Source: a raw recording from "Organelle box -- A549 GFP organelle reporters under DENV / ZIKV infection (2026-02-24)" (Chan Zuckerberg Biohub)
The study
Live A549 human lung adenocarcinoma cells, each well carrying one GFP-tagged organelle marker (MAP4, TOMM70, VPS35, ATG101, RAB11A or PEX3), are imaged in 3D every 6 h on a spinning-disk confocal. Conditions are two uninfected replicate wells, dengue virus and Zika virus.

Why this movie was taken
It is one of 9 RAB11A fields from the dengue-infected well C5, part of a systematic collection and not chosen for what it shows. Left panel: GFP-RAB11A, a marker for recycling endosomes, as a maximum projection that may not span the whole cell depth (gamma 0.7, fixed contrast; the brightest parts can saturate). Right panel: label-free phase of the same field, one plane, reconstructed from brightfield. There are only 4 frames, at 0, 6, 12 and 18 h after the first; filming began a few hours after virus was added, dose not given. Scale 0.352 µm per pixel. No channel reports which cells are infected. Cells can move, divide or detach unseen between frames. Bleaching, drift and focus are uncorrected. Fields of one well may overlap and are not independent replicates.

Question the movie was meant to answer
In a well given dengue virus, do the RAB11A signal and the cells' appearance and number change over 18 h, and if so how?

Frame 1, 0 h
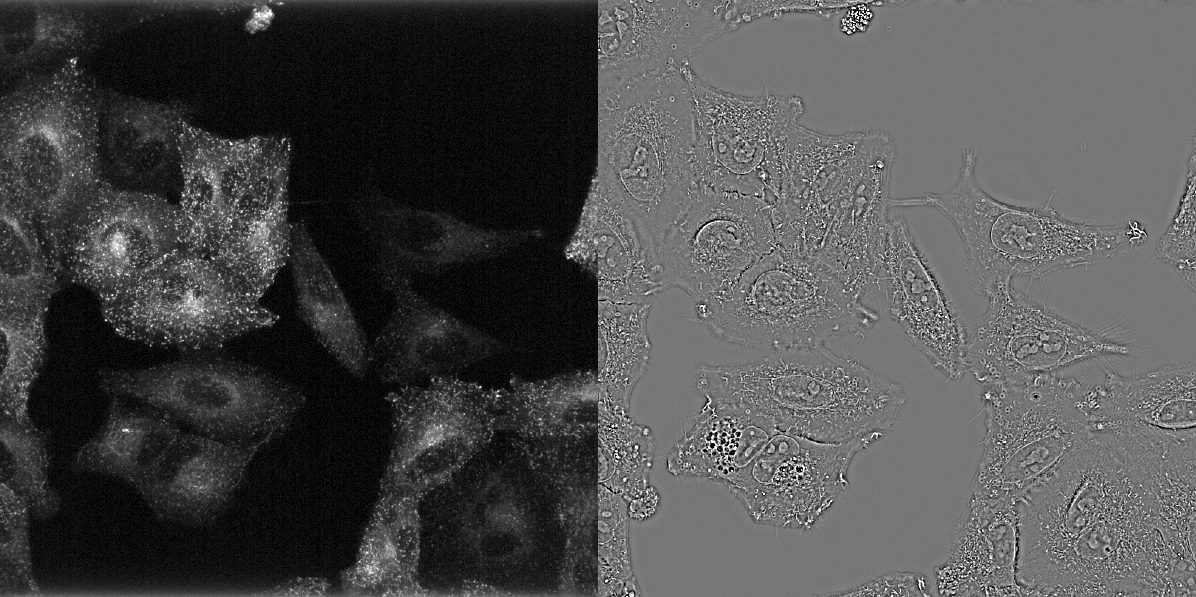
RAB11A is a small GTPase on recycling endosomes, the carriers that return internalised receptors and membrane to the cell surface. In other cells these carriers travel on microtubules between a compartment near the centrosome and the cell edge, where motors and tethers help deliver them. These A549 cells show that layout: GFP-RAB11A marks many separate puncta out to the margins, and several cells also have a dense cluster beside or over the nucleus, probably the pericentrosomal recycling compartment. Neighbours differ widely in brightness, most likely because they express different amounts of tagged protein, so the signal cannot identify infected cells.

Dengue enters by endocytosis, replicates on remodelled ER and leaves through the secretory pathway. The experiment asks whether that load alters recycling endosomes or cell survival.

A few hours after virus was added, the population looks largely healthy. Most cells are flat and attached, with clear nuclei and nucleoli, in islands separated by open space that leaves room to spread or divide. Two adjoining cells below the central island already hold vacuoles beside their nuclei. The vacuoles have the opposite phase contrast to the dense nucleoli, so they are probably fluid-filled rather than lipid droplets. In the more vacuolated cell GFP-RAB11A already forms a faint lattice among them, with one bright streak, so recycling membrane may lie against the vacuoles from the start. A few granular clumps are probably debris or dying cells. Vacuoles and clumps could both reflect ordinary culture stress, so neither can yet be assigned to dengue.

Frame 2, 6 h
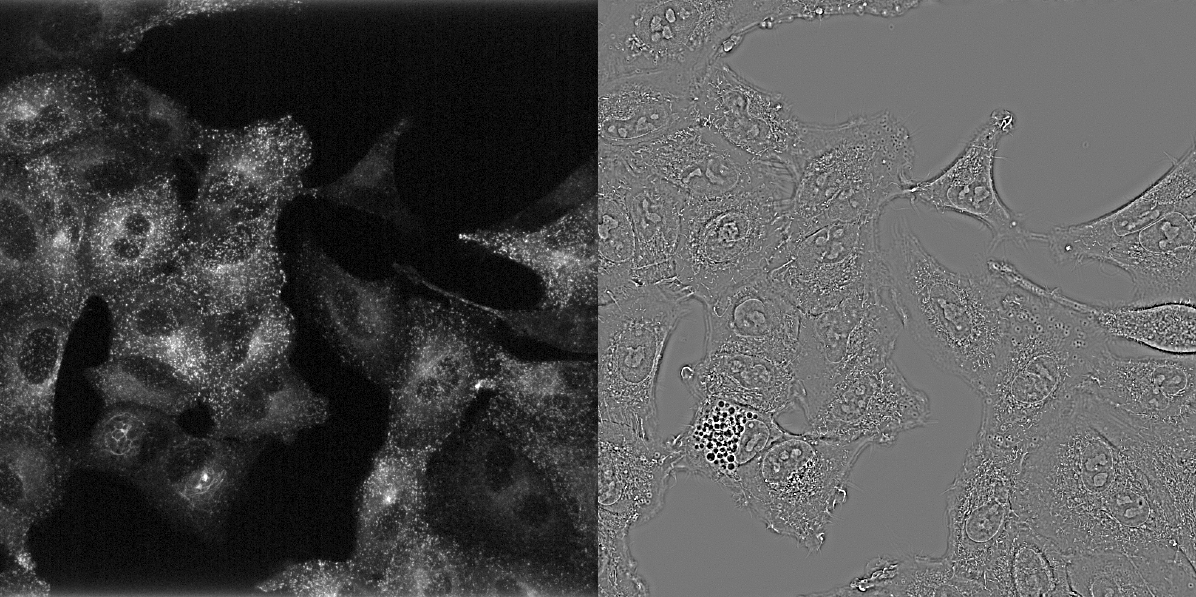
The population is still growing and spreading rather than dying. The central island has widened and closed most of the gap to the cells on its left and to the vacuolated pair below, and the spindle-shaped cell beside it has flattened. Where one large bright cell and one dim cell lay at the island's lower edge, there now appear to be two smaller cells of each brightness, probably daughters of divisions missed between frames.

RAB11A carriers remain punctate and reach the margins in most cells, so there is no general collapse of recycling. One island cell has exchanged its compact cluster for puncta spread around the nucleus, which could reflect cell-cycle state or movement.

The clearest change is in the vacuolated pair, whose cells now diverge. The left cell's vacuoles are larger and more numerous, and the faint RAB11A lattice among them has sharpened into a bright meshwork. Its neighbour has lost most of its few vacuoles, yet its RAB11A has gathered into bright clumps ringed by curved strands beside the nucleus. RAB11A may be joining vacuole membranes in the first cell, or cytoplasm may be squeezed between them. Squeezing explains the neighbour poorly, because its strands form where few vacuoles remain; a tubular recycling compartment is a better guess there. Because the vacuoles preceded this interval, dengue remains unproven as their cause.

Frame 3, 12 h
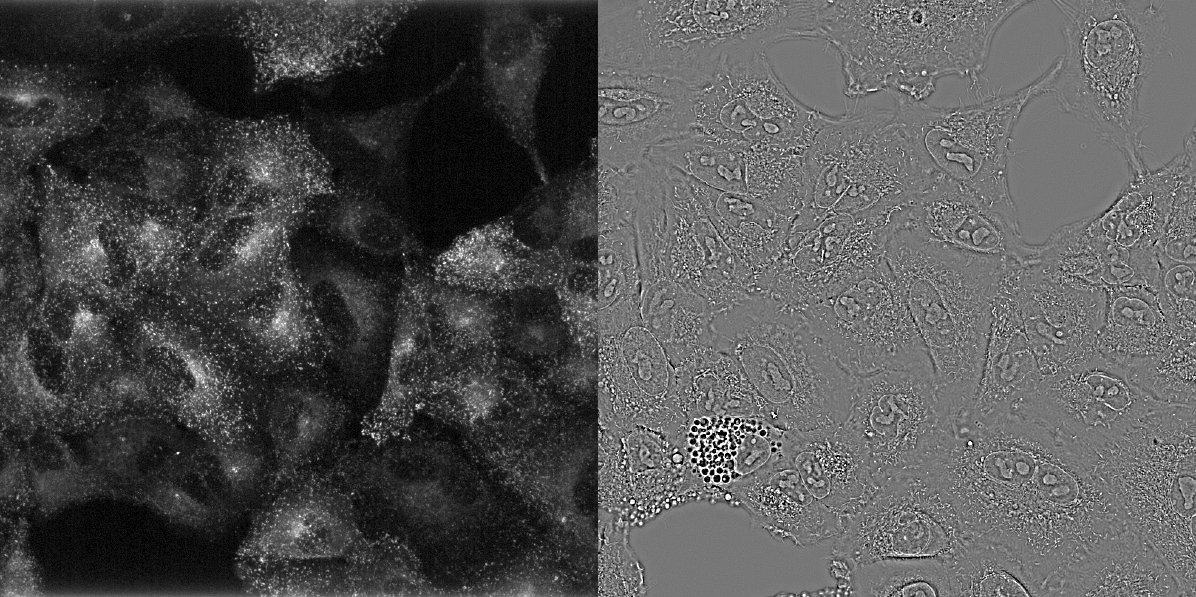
The population keeps filling its space: the open channel between the central island and the cells to its right has closed, and more nuclei now share a nearly continuous sheet, with cell cover up from about 70% to 90% of the field. Division, spreading and cells arriving from outside the field probably all contribute. Nuclei and nucleoli mostly look intact, so no widespread dengue-induced death is visible.

RAB11A carriers still reach cell margins, and several island cells again show compact clusters beside the nucleus, which suggests that the earlier dispersal was reversible or cell-specific. One elongated cell concentrates puncta at its protruding tip, possibly delivering membrane or adhesion receptors there.

The two cells of the vacuolated pair have taken different paths. The first remains attached and packed with still more vacuoles, yet its bright RAB11A meshwork has faded to a weak haze with a few puncta. Vacuoles therefore persist without strong RAB11A enrichment: recruitment may have been transient, or the membranes may now lie outside the projected depth. Its neighbour has probably divided, because two smaller nuclei now abut where one large nucleus lay, with granular cytoplasm on their outer sides; its bright RAB11A clumps and strands are largely gone, as would fit a recycling compartment dispersed and rebuilt through mitosis. A cell touching the vacuolated one now carries round, dense beads along its free edge, either blebs or droplets, but keeps its nucleus and stays spread, so this is not yet death. Infection remains unproven.

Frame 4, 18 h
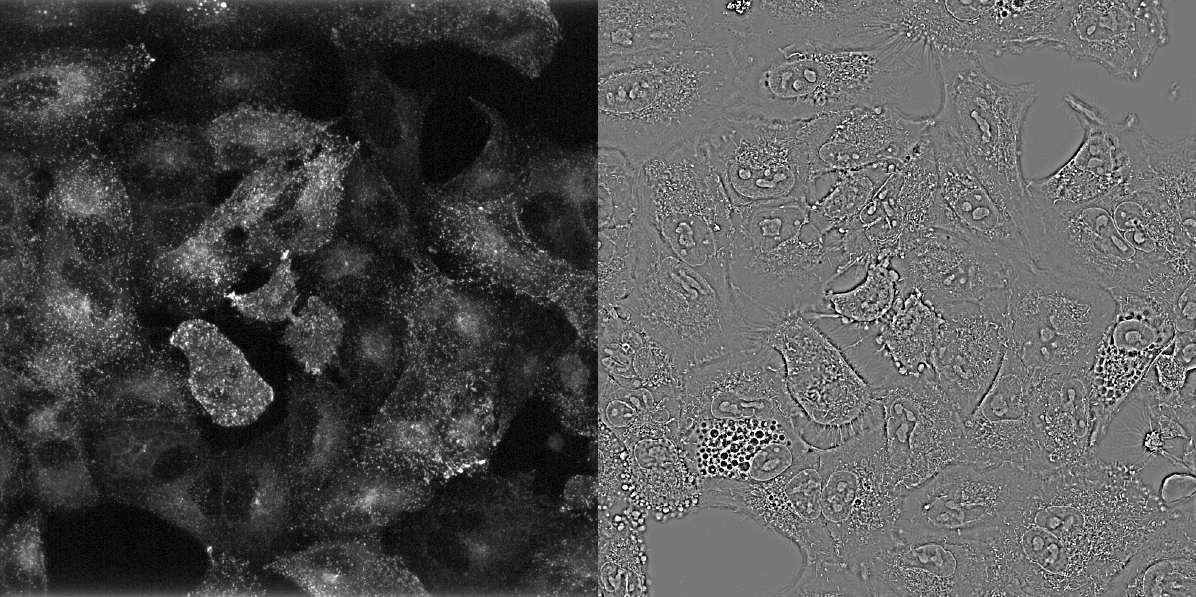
A few cells have switched from spreading to retracting, while the sheet as a whole still covers slightly more of the field and most cells stay attached with intact nuclei. In the central island, one cell has drawn in to a compact body fringed by fine fibres, probably retraction fibres still anchored to the substrate. Its RAB11A puncta are scattered throughout, with no distinct cluster beside the nucleus. Two small cells nearby meet at a narrow contact, with beaded, bleb-like margins and RAB11A bright at their outer tips. They could be daughters respreading after a missed division, or cells contracting under stress; folded, thicker edges would also brighten the projection. Retracted, fibre-fringed cells and beaded cells also occur in the uninfected wells, so neither form points to dengue by itself.

Elsewhere in the sheet, a gap has opened around a shrunken granular remnant with radiating fibres, suggesting local detachment or death. Beside it, another cell is now packed with vacuoles but only dimly labelled. The original vacuolated cell persists, attached and nucleated, with a weak RAB11A lattice and one brighter node among its vacuoles, far fainter than the earlier meshwork. Vacuolation therefore does not require strong RAB11A enrichment, although some recycling membrane may still lie among the vacuoles. Its neighbour, now two nuclei side by side, again holds small vacuoles.

Dengue has been reported to vacuolate human monocytes within a day in whole-blood culture [PMC8121593], so a viral effect is possible here, but vacuolation has other triggers. Crowding, division and migration could explain the retraction; without infection labelling the cause stays open.

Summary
RAB11A directs recycling carriers that return internalised membrane and receptors to the cell surface. In these A549 cells it marks puncta reaching the margins and, in some cells, a compact cluster beside the nucleus. This layout persists throughout, although cluster compactness varies between cells and frames.

From 0 to 12 h the cells spread and the population probably grows, turning separate islands into a nearly continuous sheet. Division, migration and spreading could all contribute, but 6 h gaps hide individual events. Two adjoining cells already contain vacuoles at 0 h, and in one a faint RAB11A lattice lies among them. By 6 h that cell's vacuoles enlarge and the lattice brightens into a meshwork, which fades by 12 h and is only weakly visible at 18 h while the vacuoles remain. Its neighbour loses most of its vacuoles as RAB11A gathers into bright clumps and strands at 6 h, then probably divides by 12 h.

At 18 h a few cells have retracted, another is packed with vacuoles, and a shrunken granular remnant suggests local death or detachment. Most cells remain attached with intact nuclei, so damage, whatever its cause, is local.

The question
The movie answers partly. Cell cover rises from about 63% of the field at 0 h to about 90% at 12 h and does not fall by 18 h. Visible nuclei roughly double by eye, from about 22 to more than 40, though movement across the field edges prevents a firm count. Three uninfected fields fill in similarly, so dengue exposure did not visibly stop this field from filling. The clearest appearance changes are vacuole enlargement from 6 h, and retraction, a second heavily vacuolated cell and probable local death at 18 h.

RAB11A shows no sustained, population-wide redistribution or loss; its mean signal over covered area changes by less than a tenth. It changes locally in the vacuolated pair, most strongly at 6 h, and in retracted cells at 18 h. Retracted and beaded cells also occur in uninfected wells. Packs of dark vacuoles were found only in this field among three dengue and three uninfected fields compared. With two other dengue fields lacking them, that is not a well-wide response, and too few cells show it to assign a cause. Whether dengue causes any change is not answered, because infected cells are unmarked.

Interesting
1. The vacuolated cell stays attached with a visible nucleus for 18 h, while RAB11A among its vacuoles goes from faint to bright to faint. RAB11A may join the vacuole membrane temporarily. Persistence is well supported; recruitment is a guess, since squeezed cytoplasm could look alike. The vacuoles contrast oppositely to dense nucleoli, so they are probably fluid-filled, as in vacuolation by macropinocytosis described in drug-treated A549 cells [PMC9267113]. Full z-stacks with RAB11A, LAMP1 and a fluid-phase dextran would test it, with free GFP as control and lipid dye to exclude droplets.

2. The neighbour shows that vacuoles can regress: it loses most of them by 6 h, forms bright RAB11A strands, and probably divides by 12 h; small vacuoles are back at 18 h. RAB11A tubules might help retrieve vacuole membrane, but the strands could equally be a cell-cycle change. Regression is clear, the link to RAB11A weak. Imaging every few minutes with a DNA marker and dextran would establish the order.

3. Retracted cells at 18 h keep many RAB11A puncta but lack an obvious cluster, and small cells concentrate RAB11A at their outer tips, as one elongated cell did at 12 h. The central organiser may disperse as adhesion changes, and tip carriers may supply membrane or integrins, but thicker edges could explain the tips. Confidence is low; centrosome and volume markers and integrin-recycling assays, with and without RAB11A depletion, would help.

